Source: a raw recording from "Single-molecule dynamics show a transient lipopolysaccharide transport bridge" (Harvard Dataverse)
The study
The authors label one subunit of the machine at a time (LptA, B, C, D or E) in bacteria, inferred to be live Escherichia coli, and film single molecules. By general knowledge, these proteins carry LPS from the inner to the outer membrane.

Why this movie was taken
It is one of several recordings of labelled LptB in cells carrying an arabinose-inducible LptC-LptA fusion protein, collected with and without arabinose. This one is induced, according to the file name; concentration unknown. Grey is LptB, the cytoplasmic ATPase of the inner-membrane complex (tag and dye unknown; subunit inferred from strain numbers). TIRF lights only the cell side next to the coverslip; cell outlines are not shown. Frames are 0.50 s apart, the slower type of recording used for spot lifetimes: 150 frames, 0 to 74.8 s, the start of a 200 s recording. No stimulus is recorded during the movie. The view is a spot-rich 30.7 µm crop, 0.080 µm per pixel, smoothed, background-subtracted, with fixed contrast and no bleach or drift correction. Spots can also vanish by bleaching, blinking or leaving the lit zone; some may be dye stuck to the glass. Brightness and spot counts are not comparable between movies.

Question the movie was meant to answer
How long do labelled LptB spots last, and how do they behave, when the fusion is induced, compared with uninduced controls?

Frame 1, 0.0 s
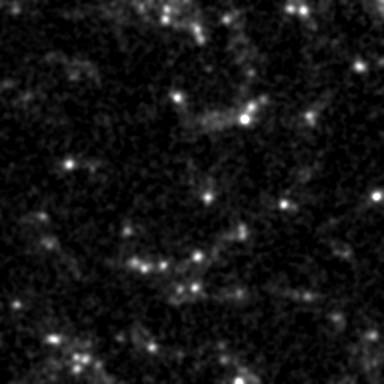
In this system, LptB is the motor at the base of the LPS export machine. In *E. coli* generally, two LptB subunits sit under the membrane proteins LptF and LptG, with LptC alongside; ATP hydrolysis by LptB drives LPS out of the inner membrane and onto LptC. LptA then forms a periplasmic bridge to LptD-LptE, which inserts LPS into the outer membrane. Because LptB itself is cytoplasmic, its motion should report what the inner-membrane complex is doing: a free complex can diffuse in the bilayer, whereas one bridged to the slow outer membrane should be held nearly still. The induced LptC-LptA fusion could change that if it joins the complex, by either favouring or impairing bridging; the lifetimes of LptB spots are the test.

At the start, labelled LptB is present as several dozen compact spots, some alone and some in pairs or short rows. Their tightness suggests molecules that stayed nearly put during the exposure, though one frame cannot show how long they stay. Fainter elongated haze around some spots probably marks cell bodies, from mobile or out-of-focus LptB or autofluorescence. The brightest spots may hold several dyes, including both LptB copies of one complex, or may be dye on the glass.

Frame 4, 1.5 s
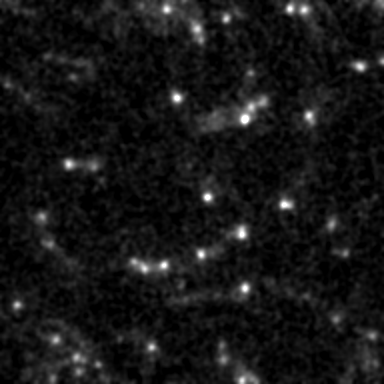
Most labelled LptB stays held in place. The majority of the bright spots, including the pair side by side and the row of three in the lower half, keep their positions for 1.5 s. A freely diffusing inner-membrane complex would typically wander several tenths of a micrometre in that time, so these molecules are probably confined, as bridging to the outer membrane would produce. Glass-bound dye would look the same.

A smaller share is less stable. One bright spot near the right edge loses more than half its light within 0.5 s and is gone by 1.0 s, and one in the lower centre disappears abruptly by 1.5 s; release into fast diffusion or bleaching could explain either. A weak spot about 3.7 µm away sharpens and brightens threefold by 1.0 s, perhaps a mobile LptB being captured. It lies in what looks like the next cell in line, so it is probably a different molecule from the one lost. Beside one fixed spot, a neighbour seen at 0.5 s gives way to a faint arc at 1.0 s, possibly LptB moving around a cell end. This supports the earlier view that some of the haze is mobile LptB.

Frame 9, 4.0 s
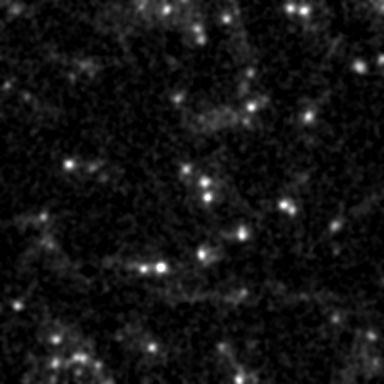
Mobile LptB appears to be settling into held complexes, which strengthens the earlier capture idea. Around the fixed spot near the centre, diffuse signal comes first. One spot about 2.6 µm away is faint at 2.0 s and sharp by 2.5 s; a second emerges about 1.1 µm away at 3.0 s, where haze lay just before. The second then stays put to 4.0 s, as expected if a diffusing inner-membrane complex became bridged. The first creeps about 0.4 µm while staying sharp, so it is slowed rather than rigidly held. Dye recovering from a dark state could also contribute.

Loss runs alongside gain. One of the brightest spots is steady through 3.0 s, then leaves only a faint remnant at 3.5 s while its neighbour persists. So abrupt a drop fits bleaching or release; the haze beside it does not brighten, so release is not shown. The row of three also loses its outer member by 2.0 s, while the other two remain.

Many other molecules, including the side-by-side pair, have now held position for 4 s. Another LptB spot dims at 2.0–2.5 s and recovers in place, so brief dimming need not mean dissociation.

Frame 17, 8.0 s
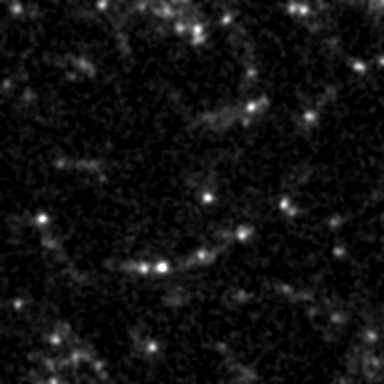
LptB is now showing two kinds of holding: brief stops of seconds or less, and attachments that outlast the 8 s seen so far. Near the centre, the two molecules that seemed to settle at 2.5–3.0 s disappear, while the spot beside them stays fixed. The nearer one is lost by 5.0 s. The other blurs out at 5.0 s, is back at 5.5 s about 0.3 µm from where it was, and is gone by 7.0 s. If those arrivals were captures, they lasted roughly 2 and 4 s, the longer one interrupted, perhaps weak or failed bridges; bleaching or blinking could equally end them.

Gains continue. Toward the left, a weak LptB spot sharpens at 4.5 s, doubling in brightness, and holds to 8 s. Above it, a diffuse neighbour condenses only around 6.5 s and then blurs again, suggesting stops shorter than about a second. The bright spot beside that neighbour dims and shifts about 0.7 µm outward, so it is probably either not rigidly tethered or replaced by another molecule.

The lower-centre spot that dimmed and recovered earlier falls again at 4.5 s and mostly stays at about two-thirds of its first brightness, as if one of several dyes was lost after blinking. Both survivors of the row of three remain held.

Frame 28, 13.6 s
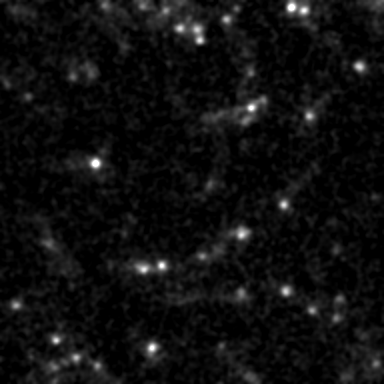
Labelled LptB keeps exchanging between bright held spots and diffuse signal, and this interval gives the clearest candidate capture yet. Toward the left, an LptB signal stays smeared along about 3 µm, roughly a cell's length, through 11.0 s. It gathers into a soft patch at 11.5 s, then becomes a sharp, bright spot by 12.0 s that stays put to 13.6 s. The cell's total signal about doubles as the spot forms, and the smear around it does not lastingly weaken, so most of the spot's light was not in the visible smear beforehand. A diffusing complex that had spent time on the unlit side of the cell and then joined a bridge would do this; a dye recovering from a dark state would too. Two weaker spots in the lower right also sharpen, by 9.0 s and 12.6 s.

Longer attachments now end too. A fixed spot near the centre and a left-hand one both hold to 11.5 s and are gone by 12.6 s; faint haze lies near each, but it was there before, so release cannot be told from bleaching. One member of a close pair disappears by 13.6 s while its partner holds. The upper-right pair has held throughout, so holding times remain widely spread.

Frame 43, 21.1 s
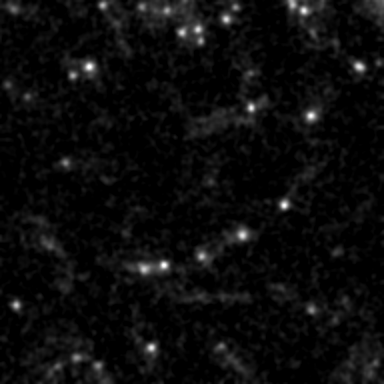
Held LptB keeps disappearing and reappearing, but the losses do not show whether complexes let go. The LptB that docked toward the left at about 12 s stays sharp through 18.1 s and is gone at 18.6 s, a hold of about 6.5 s. A smear about 3 µm long lies along the same cell afterwards, fading by 21.1 s, yet it is no brighter than the smear there before docking, and the cell's total signal falls by half. Bleaching of one fixed dye fits this well; release would fit only if the freed complex spends most of its time outside the lit zone. A weaker spot 2.2 µm away remains.

In the lower right, a held spot gives way to a streak at 17.1 s, is back at its old site by 17.6 s, flickers and is almost lost at 21.1 s. Rebinding at a fixed outer-membrane partner would explain this; blinking could too. Near the centre, LptB stops for a second or so at a time, as at 14.6 and 17.1 s. Near the upper left, one LptB sharpens by 15.6 s, then shifts about 0.8 µm while its neighbour stays fixed, so it is loosely confined or replaced.

The two survivors of the row of three still hold after 21 s, while one of the upper-right pair dims from about 18 s.

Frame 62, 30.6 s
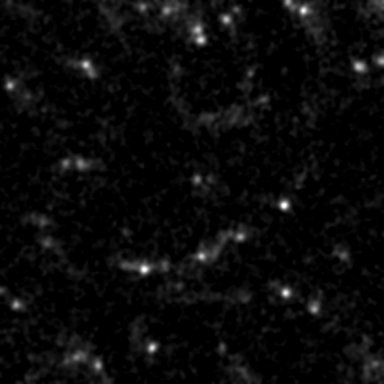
Inner-membrane complexes appear at places LptB has just left, and some of the longest attachments weaken. In the lower right, the spot almost lost at 21.1 s is back by 22.1 s, within about 0.2 µm of its old site, and holds to 30.6 s. This is either rebinding at a fixed outer-membrane partner or a blinking dye, rather than a fresh capture elsewhere.

One survivor of the row of three holds through 28.1 s, then falls to less than half its brightness by 29.1 s, leaving its partner fixed and a weak signal at its own site. Signal along the same cell fluctuates without a lasting rise, so loss of one of several dyes or partial release are both possible. Nearby, another long-held bright LptB blurs from 27.6 s; by 30.6 s a weaker remnant and a streak toward its neighbour remain, so a complex may be loosening.

Near the centre, LptB condenses from haze, peaks at 26.1 s, and then alternates about once a second between a spot (28.1, 29.6 s) and a smear (29.1 s): brief stops, with rebinding or blinking. About 1.9 µm from a fixed spot, another LptB appears by 22.6 s and is gone by 26.1 s without a visible smear, leaving bleaching or release open.

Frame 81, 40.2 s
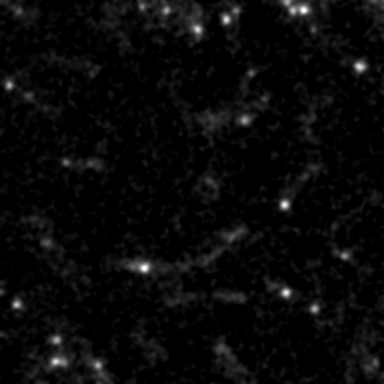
LptB repeatedly returns to places where it was held before. In the lower centre, the LptB I described as loosening is back at full brightness at its old site by 32.1 s, which weakens that reading; rebinding or dye recovery is likelier. It blurs at 33.6 s and is gone by 34.1 s, leaving the smear already present there. A spot stops briefly 1 µm along at 36.1 s. The neighbour holds through 35.1 s and is lost by 36.6 s. Mobile signal persists along both stretches to 40.2 s but does not brighten as the spots vanish, so bleaching remains possible.

The faded row member also recovers: the weak signal at its site rises to nearly full brightness by 34.6 s, creeps about 0.5 µm, and is lost by 38.2 s, while its partner stays fixed at 40 s. In the lower left, a spot condenses from a streak by 34.6 s at a site that LptB vacated around 17 s, and a second sharpens by 38.7 s. In the upper centre, a weaker spot present from 38.2 s sits within about 0.1 µm of the bright one lost at 3.5 s.

Elsewhere, a bright lower-left spot vanishes by 32.1 s and the right-edge pair loses one member by 33.6 s, with bleaching or release unresolved. Several LptB molecules keep their places throughout.

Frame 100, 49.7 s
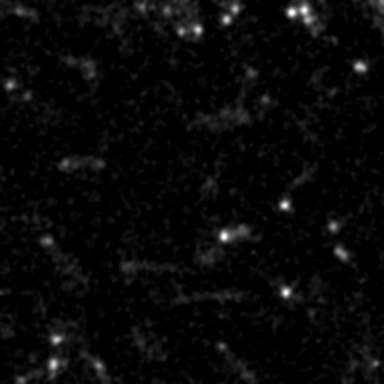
Held LptB is gained and lost within about a second in nearby cells. In one place, mobile LptB stays spread along about 4 µm through 44.2 s, then a bright spot stands there at 44.7 s. It settles over about 0.4 µm in its first 1.5 s and then keeps its place to 49.7 s, as expected if a diffusing complex became bridged. The surrounding smear does not thin as the spot forms, so other LptB still roams there, and the newcomer probably came from outside the lit zone or from a dark dye.

About 7 µm away, the last member of the row of three, held since the start, falls from near full brightness at 43.2 s to almost nothing at 43.7 s. A smear remains along its cell to 49.7 s, but it does not brighten, so bleaching fits at least as well as release.

The upper-centre stop from 38–40 s was brief: it weakens by 41.7 s and becomes a smear again. In the lower right, one LptB held through 49.2 s vanishes by 49.7 s without a clear smear, leaving bleaching or release open. A third LptB appears beside the upper-right pair at 49.7 s. Other attachments persist.

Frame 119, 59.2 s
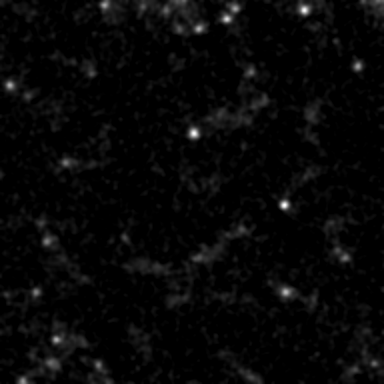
One holding site is used again within about a second, either by rebinding to an outer-membrane partner that stays put or by a blinking dye. The bright LptB near the lower centre, which docked at 44.7 s, drops to a weak smear at 50.7–51.2 s, returns by 51.7 s within about 0.2 µm and at the same brightness, and is gone again at 57.2 s. The smear was already there and does not brighten at either loss, so blinking then bleaching remains likely.

Near the centre, a bright LptB flashes up at 53.2 s, slides about 0.4 µm and is gone by 54.7 s; another stop at nearly the same place lasts from 57.2 to 58.2 s. These are holds of only a second or so.

In a cell about 8.6 µm from the first site, a probable capture occurs: a weak spot flickers at one end of the smear from about 51 s, then a bright LptB stands there at 57.7 s. It shifts about 0.3 µm by 59.2 s while other held spots do not, so it may be loosely confined.

The upper-right cluster of three drops to two by 52.7 s and one by 57.7 s, without clear smears, so bleaching is as likely as release. Several other LptB molecules stay held throughout.

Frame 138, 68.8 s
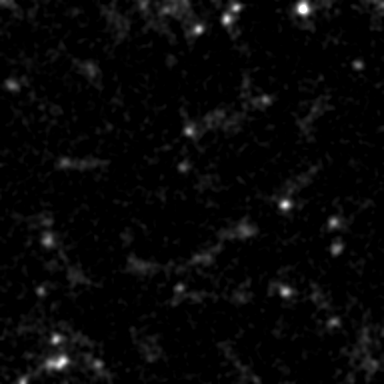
Inner-membrane complexes keep reappearing at used sites late in the recording. Toward the right, two weak LptB spots about 2.2 µm apart flicker up from 62–64 s, are both clear at 65.8 s, and are present at 68.8 s after further dimming. LptB was held at or close to both places earlier, until about 53 and 61 s, so this looks like re-occupation of two holding sites, or blinking dyes, rather than two new docking places.

Below them, a bright LptB spot appears at 63.8 s, holds to 66.3 s, is almost gone at 67.3–67.8 s and returns weakly at its site by 68.3 s. This too is a place where LptB was held during the first 20 s. No strong smear came before it, so blinking or entry into the lit zone is as plausible as capture and rebinding.

The molecule I called loosely confined keeps drifting by 0.3–0.4 µm at its cell end, dimming by 67.3 s, while other held spots stay fixed; this supports a soft tether or local trapping. An upper-right spot brightens by roughly 40% from about 67 s, perhaps a second LptB or dye joining it. A weak new spot appears near the centre at 68.8 s.

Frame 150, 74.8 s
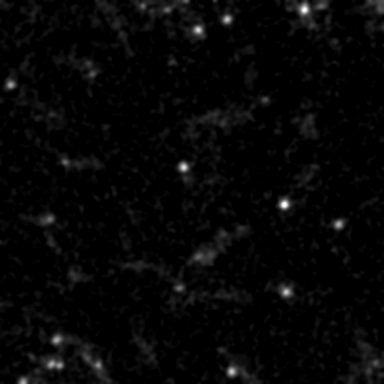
LptB is still being held, lost and held again as the movie ends. The weak spot that appeared near the centre at 68.8 s sharpens at 70.3 s, is gone at 71.3 s, and is bright again at 73.3 and 74.8 s, each time within about 0.1–0.2 µm. Repeated rebinding at one partner would do this, and so would a blinking dye on a complex that never let go.

About 3 µm away, the loosely confined LptB at one end of a smear holds through 69.8 s and is gone at 70.3 s. Mobile signal persists along that cell but does not brighten, so bleaching explains the loss at least as well as release. At the lower edge, a bright LptB spot stands by 71.8 s on a previously diffuse streak and stays to 74.8 s, a probable capture.

Of the two molecules held toward the right since 65.8 s, one fades by 73.8 s and is lost without a clear smear. The other remains but shifts about 0.4 µm, so its tether may be loose. Single spots elsewhere also vanish without smears, consistent with bleaching or release.

Several LptB molecules stay fixed, so brief stops and long attachments coexist under induction. Whether the fusion changes that balance needs the uninduced cells and a bleaching control.

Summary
LptB powers LPS extraction from the inner membrane, and its motion reports whether the inner-membrane complex roams or is held, probably by an LptA bridge to an outer membrane whose proteins and LPS are immobile in other work (PMC11912417). Throughout these 74.8 s, labelled LptB existed in both states: held spots and signal smeared along cells. Probable captures included bright spots appearing on smears at 12.0, 44.7 and 57.7 s. The 12.0 s one lasted about 6.5 s, to 18.1 s. Its loss did not brighten the smear, and none of the other abrupt losses measured did either, so release was never shown and bleaching explains them at least as well. Some LptB stopped for only a second or so (6.5, 53.2 s), or returned to a vacated site (22.1, 32.1, 51.7 s). The row of three lost members by 2.0 s, by 29.1 s (recovering around 34.6 s, then lost by 38.2 s) and at 43.7 s, while several spots elsewhere persisted throughout. Held spots became fewer, but bleaching contributes to that. Docking therefore looks likely, but whether bridges open again is unresolved, and no LptA, LPS or outer-membrane partner was seen.

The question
Partly. With the fusion induced, visible LptB holds ranged from about a second or less (6.5 s), through several seconds (12.0–18.1 s), to the whole 74.8 s. Several spots kept their places at 0.0, 8.0, 30.6, 49.7 and 74.8 s, so induction does not abolish stable holding in every cell, unless those are all glass-bound dye; uninduced recordings contain such lasting spots too. In simple spot tracking, 45–55% of newly appearing spots seen for at least 1.5 s outlasted 5 s in four induced recordings, against 31–33% in two uninduced ones. This hints at longer holds under induction but is preliminary: the uninduced crops are more crowded, contrast differs, and the groups overlap at the strictest detection threshold. True lifetimes cannot be given, because bleaching and blinking are uncorrected and the longest holds are cut off by the recording.

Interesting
1. Holding sites appear to be reused. Of 65 holds starting after 20 s, 19 began within 0.3 µm of a place vacated at least 4 s earlier, against about 4 expected for random positions in the cell haze. One lower-left site was occupied at 8.0 s, empty at 30.6 s and occupied again at 49.7 s; a right-hand one was lit in the first 20 s and again at 63.8 s. A fixed outer-membrane partner could outlast each bridge. Confidence: moderate for the reuse, low for its cause, because dyes blink and favoured places such as cell ends were not modelled. Test: co-label LptD and measure blinking in fixed cells.

2. Some held LptB shifted 0.3–0.4 µm (57.7–67.3 s, and by 73.8 s) while neighbours stayed still. This could be a partial assembly, or a complex trapped at a cell end. Confidence: moderate for the motion, low for its cause, since replacement is possible. Test: track with cell outlines, with and without LptD depletion.

3. Pairs and rows of held LptB catch the eye (0.0 s; upper-right trio at 49.7 s), but they are not clearly more common than chance: 41% of spots at 0.0 s had a neighbour within 1.6 µm, against 34 ± 8% for random scatter. LptD clusters reported in other work needed super-resolution to be seen (PMC11912417), so they would not be resolved here. Confidence: moderate that no clustering is shown at this scale. Test: super-resolve LptB with LptD in outlined cells.

